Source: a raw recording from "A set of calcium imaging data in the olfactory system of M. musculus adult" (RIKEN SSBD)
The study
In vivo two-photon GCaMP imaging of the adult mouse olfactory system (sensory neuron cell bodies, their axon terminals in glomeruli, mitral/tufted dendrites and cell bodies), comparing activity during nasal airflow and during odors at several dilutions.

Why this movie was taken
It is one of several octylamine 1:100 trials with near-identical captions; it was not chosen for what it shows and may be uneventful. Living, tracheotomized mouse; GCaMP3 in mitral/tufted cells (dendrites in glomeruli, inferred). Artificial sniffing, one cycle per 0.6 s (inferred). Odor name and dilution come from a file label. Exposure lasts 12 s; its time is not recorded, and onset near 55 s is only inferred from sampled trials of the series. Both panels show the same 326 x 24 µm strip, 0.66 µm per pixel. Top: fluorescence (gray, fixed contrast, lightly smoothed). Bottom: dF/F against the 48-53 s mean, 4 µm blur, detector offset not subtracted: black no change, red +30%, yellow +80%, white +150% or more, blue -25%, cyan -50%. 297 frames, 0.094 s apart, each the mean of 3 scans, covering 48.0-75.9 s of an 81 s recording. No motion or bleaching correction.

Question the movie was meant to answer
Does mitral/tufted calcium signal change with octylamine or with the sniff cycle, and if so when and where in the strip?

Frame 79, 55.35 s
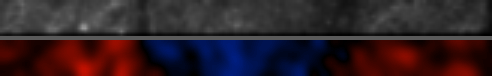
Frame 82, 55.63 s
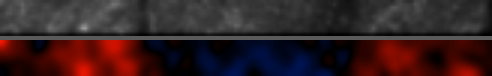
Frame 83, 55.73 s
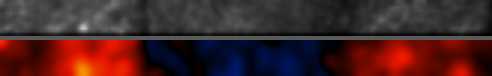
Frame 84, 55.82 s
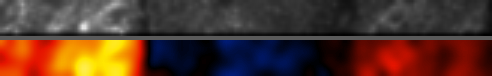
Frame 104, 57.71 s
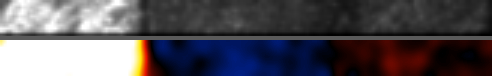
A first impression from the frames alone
Odor shifts the sniff phase of a glomerulus it barely changes in level. Seen and measured in my notes: at rest this glomerulus crests about 0.4 s after the first. During odor it crests about 0.15 s earlier in the cycle, including around 60-63 s when its mean is back near baseline, and from about 68 s it returns to its resting phase. Established: mitral and tufted cells can encode odor in sniff phase as well as rate. Inference: an average-based analysis would call this glomerulus unresponsive late in the odor while its timing is still changed. Phasic inhibition, earlier sensory input, or a small neighbour-timed signal added through out-of-focus light could each cause it.

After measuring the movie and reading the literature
Odor shifts a glomerulus's sniff timing, reproducibly
In one mouse smell-center spot that an odor dims by only about a tenth, the brightening within each artificial sniff came 0.1-0.2 of a second earlier while the odor lasted, in all four trials examined; the cause was not tested.

What could not be tested comes first: there is no sniff trace, no odor-free trial, no second odor and no input imaging, so neither the cause nor any coding role is shown. All four trials come from one field and concern one glomerulus.

At rest the three glomeruli in this strip each brighten once per 0.6 s artificial sniff, each at its own moment, the middle one about 0.42 s after the left. When octylamine arrives, the left glomerulus brightens more than threefold and the right one moderately. The middle one dims by about a tenth and in this trial regains baseline by 61-64 s. Throughout odor its crest comes 0.15-0.18 s earlier than at rest, including 60-63 s.

This holds in 4 of 4 trials: -0.14, -0.13, -0.14 and -0.20 s. Where no odor was given, 39 pseudo-onsets never moved the crest by more than 0.06 s. The change starts around the first odor cycle and reverses near 67.2 s, matching a 12 s exposure, although single cycles are noisy and movie 25's onset is hidden by frozen frames.

Stray light from the bright left neighbour is the main artefact. Through most of the odor its rhythm has the wrong timing, and the leak needed would grow from 14% to nearly 90% as the neighbour fades. There is no gradient toward the border. Subtracting or regressing out neighbours leaves the shift, which was the reader's refutation test. In the last 3 s the timing does match, so a small admixture there stays open. Registration and a smaller region change nothing. Averaging, smoothing and fixed contrast act equally before and during odor and cannot create the step.

Several measurements narrow the claim. The early dimming, 7-12%, exceeds the sniff swing of 2-4%, and movie 22 never regains baseline during odor. The early swing shrinks before recovering. The post-odor crest is about 0.1 s later than at rest in three trials, but the sign depends on the assumed sniff frequency. The two neighbours also shift, so this glomerulus is not special, and a changed airflow waveform could contribute.

Dimming with an earlier crest would fit an early, weaker input replacing a late airflow-driven one, or inhibition trimming the late part. Both are inference; PMC8059884 leans toward the input.

The nearest paper opened, PMC3260228, already reports M/T cells that redistribute spikes within a breath without rate change, and PMC7378796 reports odor-driven mitral phase advance. The probable source, Iwata et al. 2017, is titled for phase coding of odor identity but could not be read. What is left is a well replicated single example of a known kind.

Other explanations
1. Out-of-focus light from L, about 5%. Against: needed leak would be 14-21% of L early and 86-88% late in 21, and 0.11-0.21 s out of phase with L until about 64 s in 21-23. When L jumps, M falls (slopes about -1 to -5% of L over x150-310 in 21; slopes near zero or negative with SE up to 2.3% in 23, so 23 alone is weak; real inhibition could mask a small positive leak). Removing 5-10% of L leaves -0.11 to -0.16 s (21), -0.07 to -0.13 (22), -0.09 to -0.13 (23), -0.16 to -0.21 (25); removing 20% of R leaves -0.11 to -0.22. With L, R and gap as free regressors: -0.15, -0.13, -0.11, -0.19 s. The reader's refutation test was run and did not refute.
2. Clock jump or altered pump timing, about 3% as the main cause. Offset steps: M +0.22 to +0.26, L +0.06 to +0.10, R +0.04 to +0.08 s. A shared part up to about 0.08 s is possible.
3. Sniff-locked motion, about 2%. Lateral motion at sniff frequency is 0.01-0.11 display px in M for 21-23 but 0.34 in 25; registration changes nothing. Axial motion untested.
4. Noise: excluded by the pseudo-onset null and replication.
5. Processing. 3-scan averaging gives about 6.4 samples per cycle, the same before and during odor; smoothing and the 8-bit fixed contrast act alike throughout; the dF/F panel was not used; saturation is 0.2% of L pixels, none in M or R. The cropped time window cannot create the step. Averaging over M could hide cells shifting differently.

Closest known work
Nearest opened: PMC3260228, awake-mouse tetrodes: most M/T neurons keep their rate over a breath in odor but redistribute spikes within it. Same: timing change with little rate change. Differs: spikes of single units, natural breathing, not glomerular dendrites. Left as new: only that one glomerulus, dimmed by odor under artificial sniffing, shows it repeatedly.
PMC7378796 (opened): odor-evoked advance in putative mitral cells (207 vs 269 ms), graded with evoked rate; cites Fukunaga 2012 and Igarashi 2012. Same: earlier with odor. Differs: analysed for excitatory responses; here the mean falls.
PMC8059884 (opened in part): glutamate onto M/T dendrites varies in inhalation-linked latency; suppressive calcium mirrors suppressive glutamate. Differs: no phase shift of a suppressed glomerulus in the passages read.
PMC6597857 (opened in part): phasic suppression under artificial inhalation. Differs: single inhalations.
PMC8578712, PMC6325545, PMC12236928: opened for search terms only; nothing relevant found.
Iwata et al. 2017: not openable.

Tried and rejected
Fixed subtraction of L and R, free regression: shift persists, smallest -0.07 s (22, 10% of L, early odor). Other sniff frequencies: steps persist. Pseudo-onsets and split halves in odor-free time: no shift beyond 0.06 s. Registration, inset ROI, bright spot removed: unchanged. Frozen frames and saturation: do not explain it. Rejected wording: 'returns to its resting phase' (not shown in 21-23), 'barely changes in level' (early dimming exceeds the sniff swing), and my own earlier wording that the sniff swing is never smaller than at rest.

